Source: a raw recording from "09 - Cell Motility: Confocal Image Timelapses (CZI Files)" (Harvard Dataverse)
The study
Live cells carrying a constitutive red reporter were imaged hourly in hydrogels (3D culture inferred) to track motility under three conditions: Control, Stiff and CondMed (inferred: untreated, gel stiffening, conditioned medium). Each has three gels with three fields per gel, in four sessions. Species, cell type and gel composition are not stated.

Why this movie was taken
It is one recording of that collection, not chosen for what it shows: CondMed, gel 1, field 3, last session. Left (grey): red reporter, maximum projection of 27 confocal planes (nominal step 5.67 µm). Right: the same signal in red over brightfield (middle plane only), used to track gel drift. Both panels show one 639 µm field (10x/0.30, 1.07 µm/pixel). There are 10 frames, 1 h apart, labelled hours 65-74 (possibly up to 1 h earlier); what hour 0 marks, and treatment timing and dose, are unknown. Contrast is fixed within the movie and the brightest parts saturate. Drift in xy and focus is uncorrected: shared motion is not cell migration, and cells may brighten or fade by changing depth. Lack of red does not mean lack of reporter. Large round outlines are unidentified.

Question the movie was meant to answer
Do individual cells move or change shape over these 9 h, relative to the gel, and if so how?

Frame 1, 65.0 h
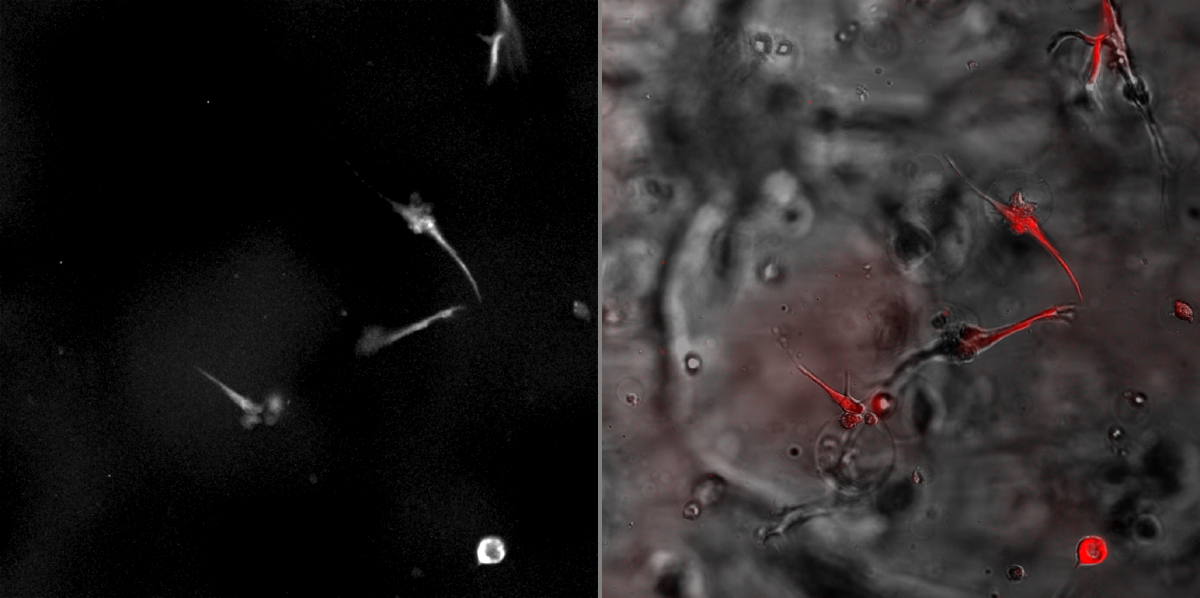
Cells carrying a constitutive red reporter are spread inside a hydrogel, apparently in 3D. In such gels, cells usually extend actin- and microtubule-supported processes, grip the matrix through adhesions, and pull with actomyosin. The body advances only if the front holds, the rear releases and the mesh gives way, by degradation, remodelling or squeezing through pores. Conditioned medium probably supplies secreted factors that could alter this balance, but one field without its control cannot show that.

At 65 h, most of the reporter-bright cells are already elongated. The central cell has a lobed body with processes at opposite ends, the longer one reaching roughly 100 µm toward the tip of a neighbour; contact is unproven in a projection. The cell below and to the side has one tapering process and a cluster of rounded lobes, which could be blebs, retracting protrusions, fragments or adjoining cells. By contrast, a very bright cell about 25-30 µm across is round; it could be unspread, preparing to divide, or dying.

Brightfield also shows branched, cell-like processes with little red. They are blurred, so they lie at another depth; they may carry reporter that is poorly sampled here, or none. These shapes show polarity, not direction of travel; migration must be judged against neighbouring gel landmarks.

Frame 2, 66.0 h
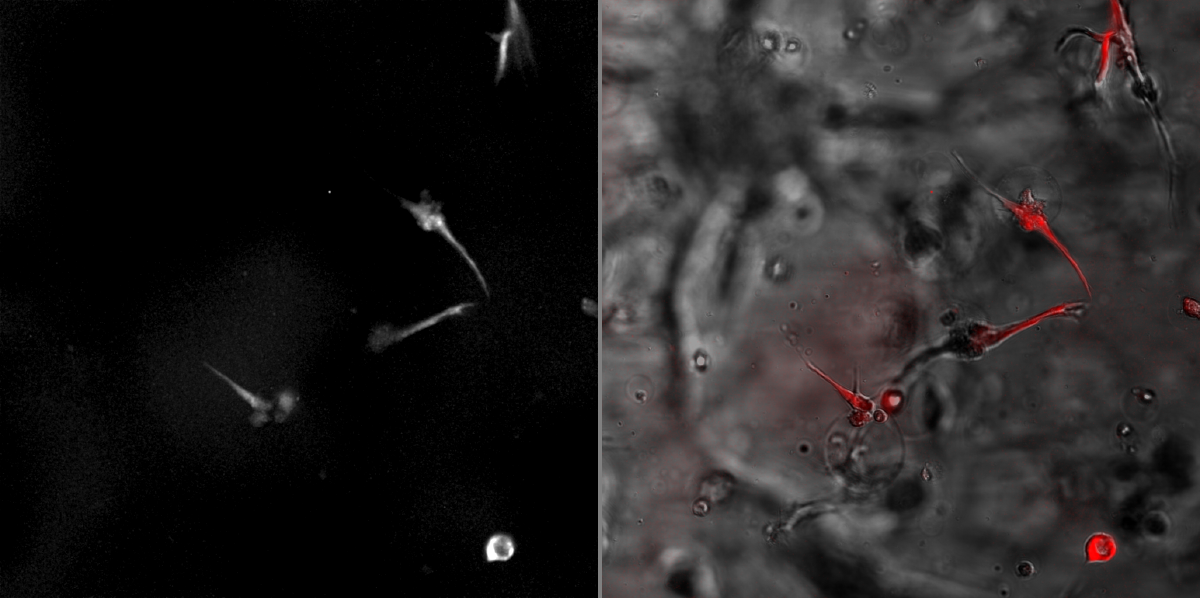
The elongated cells hold their positions and their grip on the gel over this hour. Cells, droplets and round outlines all shift together by about 10 µm, so this is drift. Once it is subtracted, neither the central cell's long process nor its neighbour's tip has clearly advanced or withdrawn, and the small gap between them persists. Stable adhesions and a surrounding mesh that has not given way probably keep these processes extended, although a paused phase of slow migration would look the same over one hour.

The lower cell keeps its tapering process and its thin side spike, while the rounded lobes at its other end differ slightly in outline. That could be cortical blebbing or just a small change in focus. Tiny beads continue the line beyond its tapering tip, perhaps a thinned process or membrane left by earlier retraction, and they too stay put. The bright round cell neither spreads nor divides.

The reporter signal has begun to fall by roughly 15-30% in the round cell, the lower cell and the central cell's body, but hardly in the sphere beside the lower cell or the cell at the field's edge. Unequal fading argues against simple bleaching; a small shift in the depth sampled is the likeliest cause, with reporter loss as the rival.

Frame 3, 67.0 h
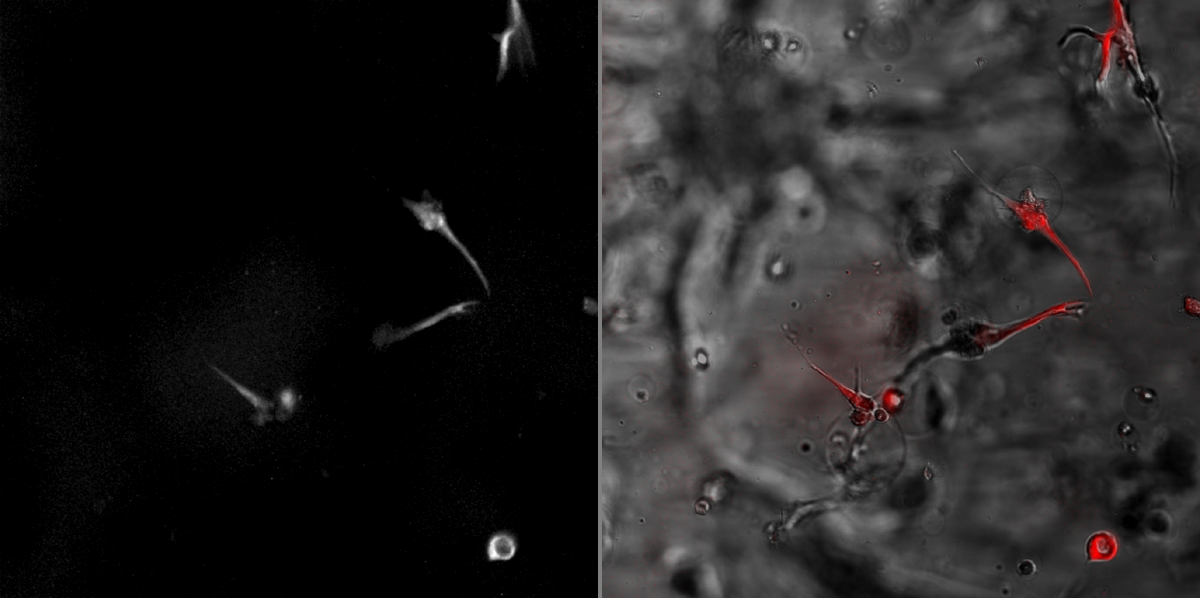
The elongated cells again stay put, and the two hours together favour stable anchorage over migration. Measured against nearby droplets and round outlines, neither the central cell's body nor its long process has clearly moved, and the gap to its neighbour's tip remains. Adhesions probably balance actomyosin tension along these processes, while the mesh around the thicker cell bodies does not yield; a slow or paused migratory cycle is still possible.

The lower cell keeps its tapering process, side spike and rounded lobes. Cortical blebs usually grow and retract within minutes, so lobes persisting at hourly sampling fit stable swellings, fragments or an adjoining round cell better than active blebbing. The beads beyond its tip also persist, joined to it by a faint strand, which supports a thinned, beaded process or retraction remnant.

The bright round cell remains unspread and undivided, but its reporter falls by about a third and its dim interior is now ringed. The lower and central cells dim too, while the sphere beside the lower cell begins to brighten. Optical sections sliding through cells at different depths would give opposite changes like these; the dim interior is then probably a nucleus or vacuole coming into view rather than newly formed.

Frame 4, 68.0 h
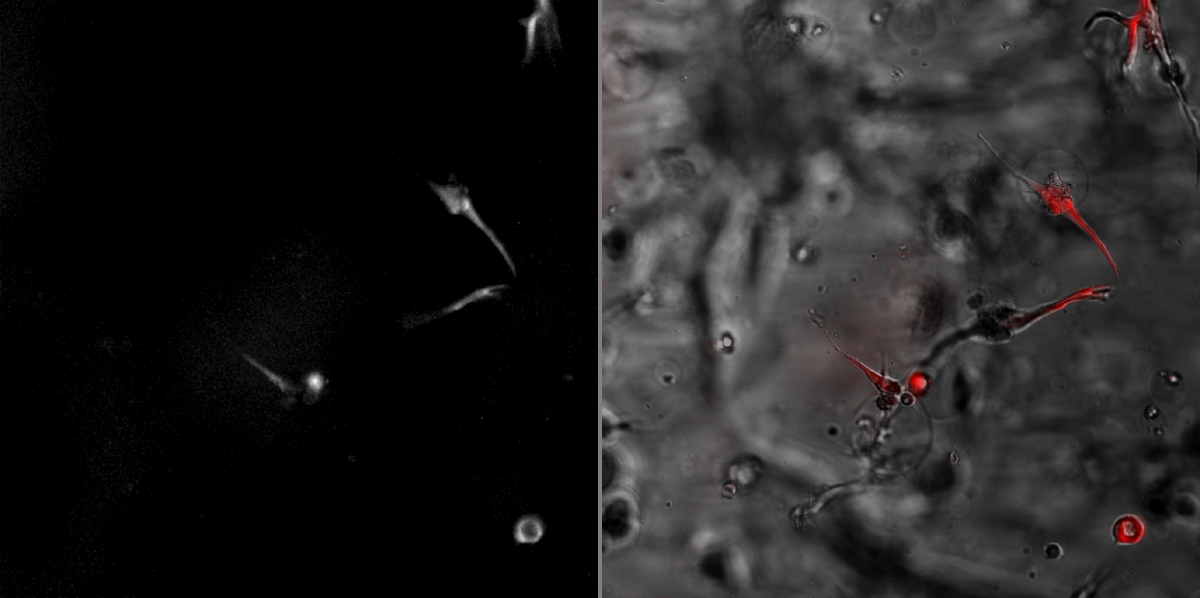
The elongated cells remain anchored through a third hour. Cells and gel landmarks moved together by about 33 µm, a larger drift than before, but after subtracting it both ends of the upper cell and the central cell's long process keep their places, with the gap between them unchanged. Adhesion and traction still appear balanced without net advance. Traction could be active, since cells can pull and recoil within an hour without leaving a trace here.

The lower cell's body, its spike and the beads beyond its tip also hold, but the last 10 µm or so of its taper now looks like a faint strand. That end may be thinning between a fixed bead and the thicker process. Alternatively, as the focus passes through it, a transparent process loses contrast: this stretch had been pale-centred before. Its brightest lobe remains a smooth, separate-looking sphere, again favouring a rounded neighbour or stable fragment over cycling blebs.

The isolated round cell keeps its small pointed corner in brightfield, while its reporter forms a dimmer, more even ring around an inner spot. The central cell's body dims and the sphere brightens at the same time. Shifting depth explains this combination better than cortical rounding. The round cell has neither spread nor divided.

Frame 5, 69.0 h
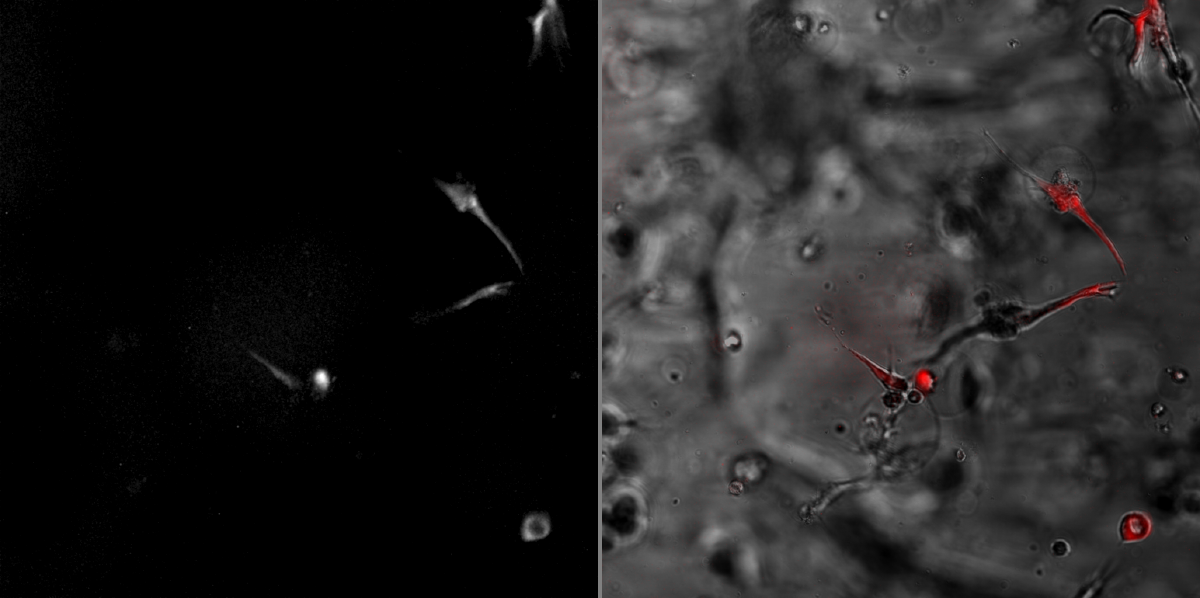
The elongated cells hold their anchorage through a fourth hour. Cells and nearby droplets share a drift of roughly 8 µm; with that removed, the upper cell keeps both ends, the central cell's long process neither advances nor withdraws, and the gap between their tips persists. Stable adhesions in an unyielding mesh still fit best, though hourly images would miss brief protrusion or pulling that recoils.

The lower cell's side spike and terminal beads keep their arrangement, and the faint strand at the end of its taper looks much as it did an hour ago, so it is not progressively retracting. Its lobes have lost most of their reporter signal while the adjoining sphere brightens further. This could mean separate compartments or cells, but they need only lie at different depths, because the focus is shifting steadily.

The isolated round cell keeps the same slightly angular outline in brightfield, and its reporter ring dims again around a dark centre. The evenness of that ring at 68 h was therefore probably a matter of which slice was sampled, not cortical change. It remains unspread and undivided.

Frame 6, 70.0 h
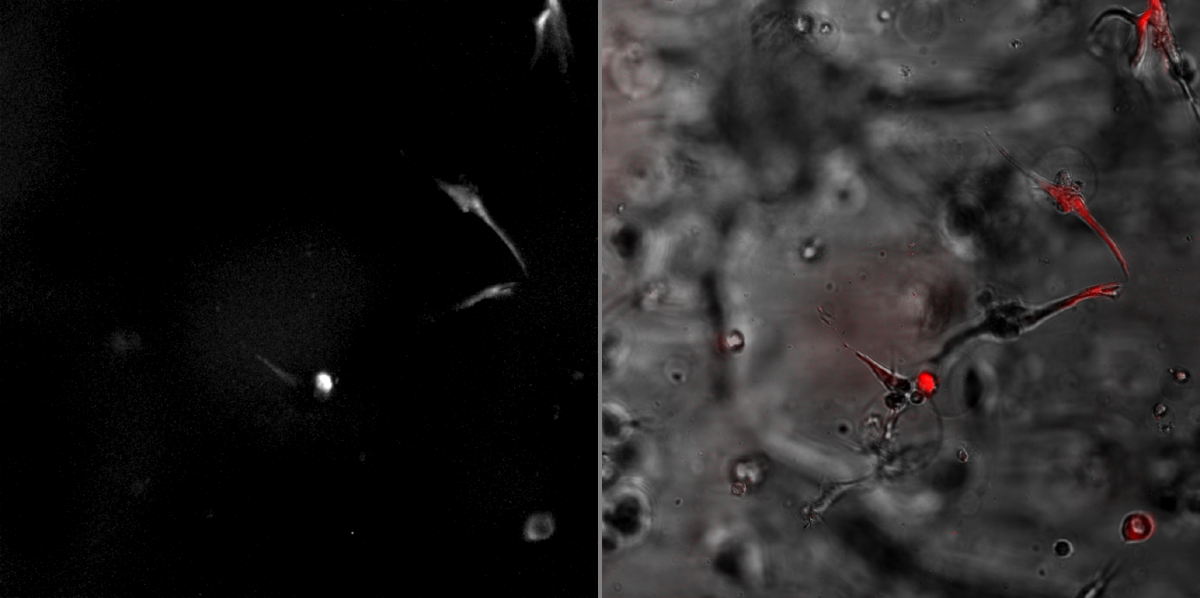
The elongated cells still hold their anchorage, and the lower cell's taper keeps the thin end it has shown since 68 h. Its thick part ends roughly 15 µm short of where it ended at 65 h, with a small bead left at the old end and only a faint strand bridging the gap; the terminal beads beyond keep their place among nearby small droplets. Local thinning under cortical tension, with the far tip still held by adhesions or trapped in the mesh, would produce this. A focus shift could also hide part of the process, because a thin transparent strand nearly vanishes when it is exactly in focus, so active withdrawal is not shown.

The upper and central cells show no clear advance, and the gap between their tips persists after a drift of about 3 µm. The central cell's labelled stretch has drawn back toward its process tip while the process itself keeps its length. The sphere beside the lower cell brightens sharply as it changes from a bright-centred, lens-like disc to a sharply textured one in brightfield: it is coming into focus, which can explain its signal without new reporter. The isolated round cell stays unspread and undivided and continues to dim. The diffuse reporter haze probably comes from out-of-focus cells rather than reporter leaking into the gel.

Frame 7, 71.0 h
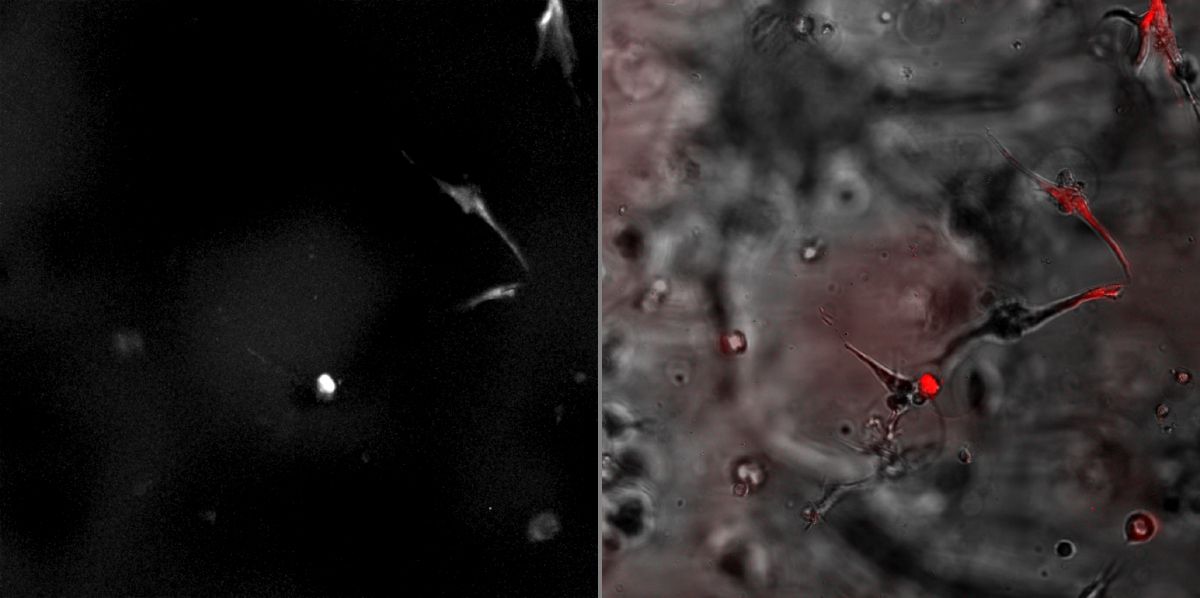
The lower cell's taper is thick again out to the old bead, so the thinning seen at 68-70 h was not a sustained retraction. Its dark outline now reaches about 15 µm farther than an hour ago, measured against nearby droplets, over the stretch that had looked like a strand. The change is abrupt while the small droplet beside it hardly alters, so cytoplasm refilling a process still anchored at its far end is possible. The steady focus shift remains a rival, since this end has also gone from pale to faint to dark. Either way it is local, with the body in place, and is not migration.

The same process has nearly lost its reporter in the projection, and the central cell's labelled stretch has shortened too. Both have been fading for hours while their brightfield contrast thickens and darkens, as happens when a cell passes out of focus, so leaving the sampled depth is likelier than losing reporter. The haze and the central cell's tip brighten, but cells in Control gels also brighten by about a third over this hour, so part of that rise is an imaging change. The upper and central cells keep their anchorage and gap; the isolated round cell remains unspread and is now blurred.

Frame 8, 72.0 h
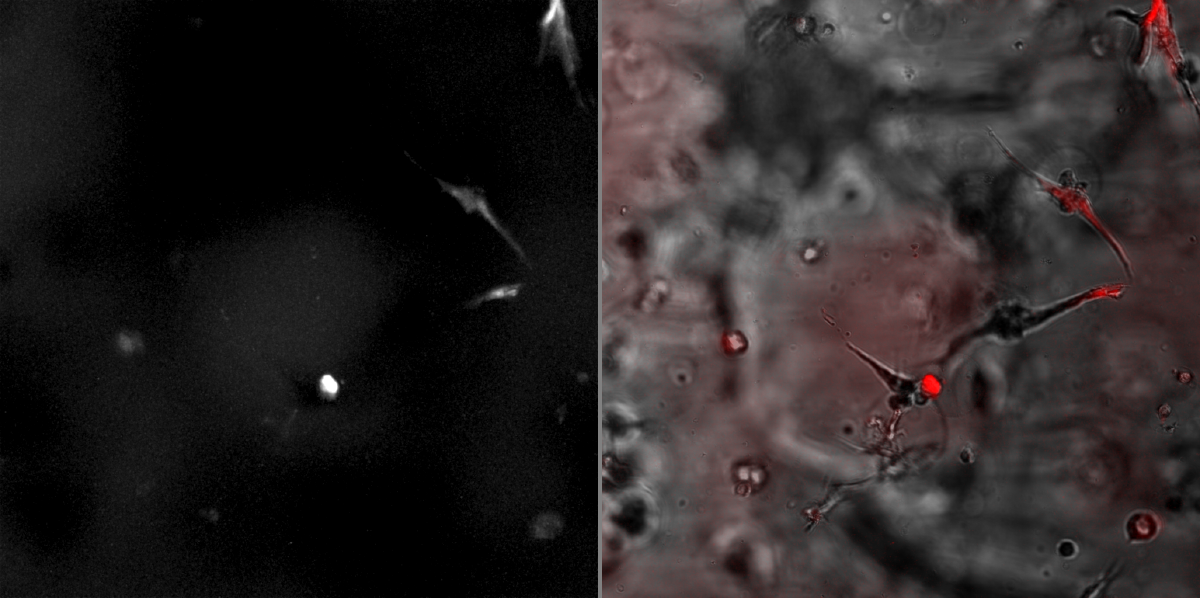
The elongated cells remain anchored for a seventh hour, and the lower cell keeps the extension it regained at 71 h. Its tapering tip stays next to the terminal beads, with nearby gel features and cells drifting only about 2 µm, so neither retraction nor further outgrowth follows. Attachment or confinement at its far end still fits, although stillness alone cannot prove live adhesion.

That process still has almost no reporter in the projection, although its edges are easy to see in the middle plane. Visible edges do not prove that it lies well inside the sampled depth: its outline has become thick and dark, the look of a defocused object, and small inert specks at other depths have gone in or out of focus with it. The sphere stays saturated while the branched processes below and a small round cell to the side brighten as they sharpen. A continuing depth shift explains all of these better than membrane damage or bleaching. The upper cell dims as well, by about a third, yet it and the central cell keep their shapes and the gap between their tips. The isolated round cell remains unspread and undivided.

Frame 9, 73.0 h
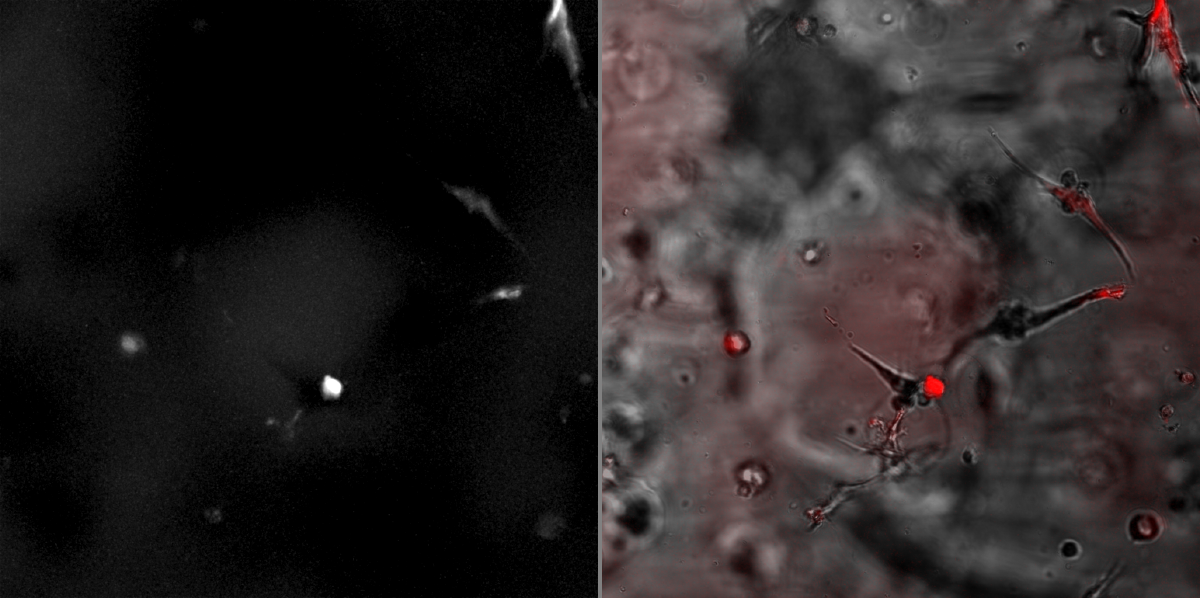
The elongated cells stay in place for an eighth hour. After a shared drift of roughly 3 µm, the lower cell's taper still sits beside the terminal beads, and the gap between the upper and central cells persists.

What changes is which cells the reporter shows. The upper cell's process toward the central cell loses about half its signal, while its brightfield outline broadens and darkens without changing length. The central cell's labelled stretch shrinks further toward its process tip, as a tilted cell would when a slice slides along it. Meanwhile the branched processes below the lower cell and a small round cell off to its side brighten and become better resolved, so bleaching alone cannot explain this. Other fields of the same gel show cells fading and appearing together over these hours, whereas cells in Control gels keep their signal. The whole gel moving in depth is therefore the simplest cause; leakage or redistribution of reporter is not needed, though not excluded.

The fading is thus no evidence that these cells are failing, and their stillness is still compatible with balanced adhesion and tension; no viability marker or traction readout tests either. The saturated sphere changes outline slightly, but it neither spreads nor divides.

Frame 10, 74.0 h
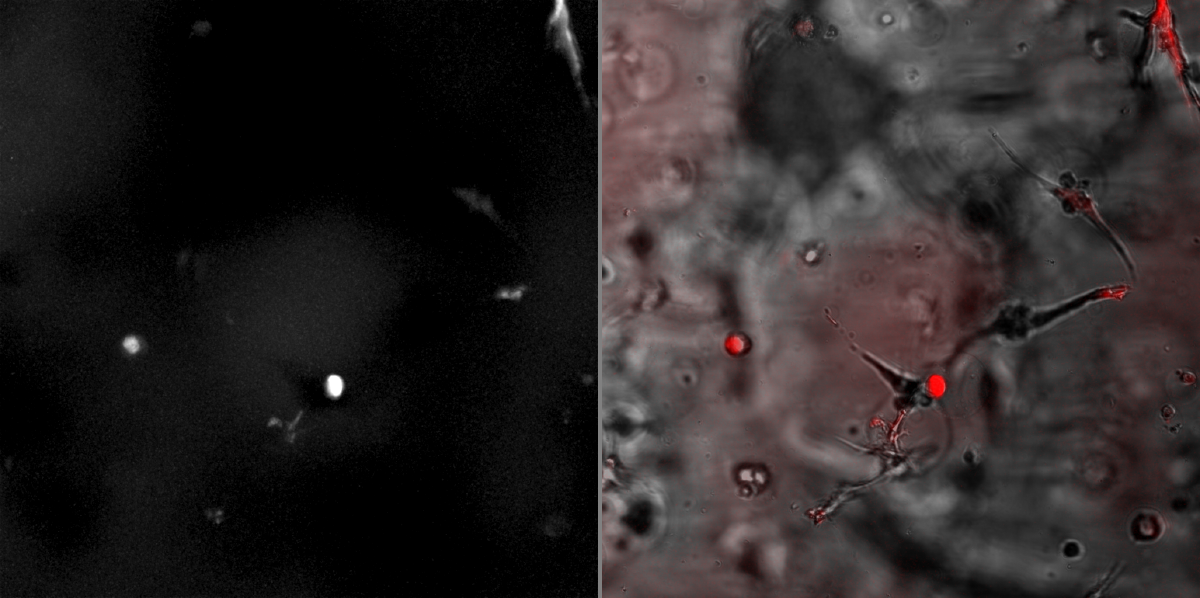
The elongated cells end the session without detectable net migration, but the lower cell's taper is pinching again near its tip. Its thick part now stops roughly 10-15 µm short of where it ended an hour ago, leaving a small bead at the old end, while the terminal beads beyond hold their place after about 2 µm of shared drift. The gap opens abruptly while neighbouring droplets blur only gradually, so real local thinning is plausible: membrane tension acting on a process whose cytoskeleton is thinning would break it into beads like this. A focus effect remains possible, and since the thin end seen at 68-70 h filled again within an hour, this need not be lasting retraction.

The upper cell's reporter dims further with its length unchanged, whereas the branched processes and the small round cell brighten as they come into sharp focus. This continues the depth shift of the gel and says little about cell health; beading could suit a failing cell but does not show one. The saturated sphere, angular at 73 h, is now a smooth oval, probably through minor cortical rounding, tilt or the slice sampled, and still undivided. The gap between upper and central cells persists.

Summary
In a 3D gel, a cell advances when its protrusions grip the matrix, actomyosin pulls, the rear releases and the mesh gives way. These cells began the session already elongated and made no detectable net advance. From 65 to 74 h they moved roughly 60 µm sideways together with neighbouring droplets, over half of it between 67 and 68 h, so that motion is drift. The spindle-shaped upper cell and the central cell below it kept their outlines and the gap between their tips. The one local change is at the end of the lower cell's taper: it was thin from 68 to 70 h, thick again at 71 h and pinched to a bead at 74 h, over about 10-15 µm.

Reporter changed far more than shape. It faded from 65 h onward in the lower and upper cells, the central cell's body and the isolated round cell, and retreated to the central cell's process tip. The sphere beside the lower cell brightened from 67 h, and a small round cell and branched processes from 70-72 h. These changes most probably show the gel drifting steadily in depth, not cells losing or gaining reporter. Anchorage in an unyielding mesh could explain the stillness; inactive or failing cells could too.

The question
Mostly answered for sideways movement. After removing drift, the upper, central and lower cells and the isolated round cell stay within about 3 µm of their starting places over 9 h, so I detect no net migration. Main outlines show no sustained change. The lower taper's thin and thick phases are the best candidate for real shape change, because two of the transitions (70-71 h and 73-74 h) are abrupt, but focus could contribute. Hourly sampling misses brief protrusion or recoil, motion in depth is masked by the focus shift, and only a few cells can be followed. Stillness cannot separate healthy anchorage from dying cells. Control and Stiff fields exist in the collection, but a handful of fields cannot show what conditioned medium does.

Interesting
1. Fading and brightening follow focus. The isolated round cell goes from solid to ringed to a blur, while the small round cell goes from a blur to a crisp disc; inert specks go in and out of focus over the same hours. Two other fields of this gel show cells fading or appearing, and two Control fields keep their labelled cells. I am fairly confident that depth drift is the main cause. What puzzles me is that a projection nominally about 150 µm deep should tolerate it, so the depth actually sampled may be thinner or offset from the brightfield plane. The raw stacks would settle this; cells that still fade after realignment in depth would be the real candidates for reporter loss.

2. Haze and some cells brighten between 70 and 73 h. Most cells in Control gels also brighten, typically by half or more, so part of this is probably a change in imaging, not a response to conditioned medium or reporter leaking into the gel. Reference beads would test it.

3. The lower taper's beads hold their place for hours while the stretch behind them thins, fills and pinches. This could be tension-driven beading of a process with a weakening cytoskeleton, reversible flow of cytoplasm, or a focus effect. My confidence is low; minute-scale stacks with membrane and actin labels, plus a dead-cell dye, would distinguish them.

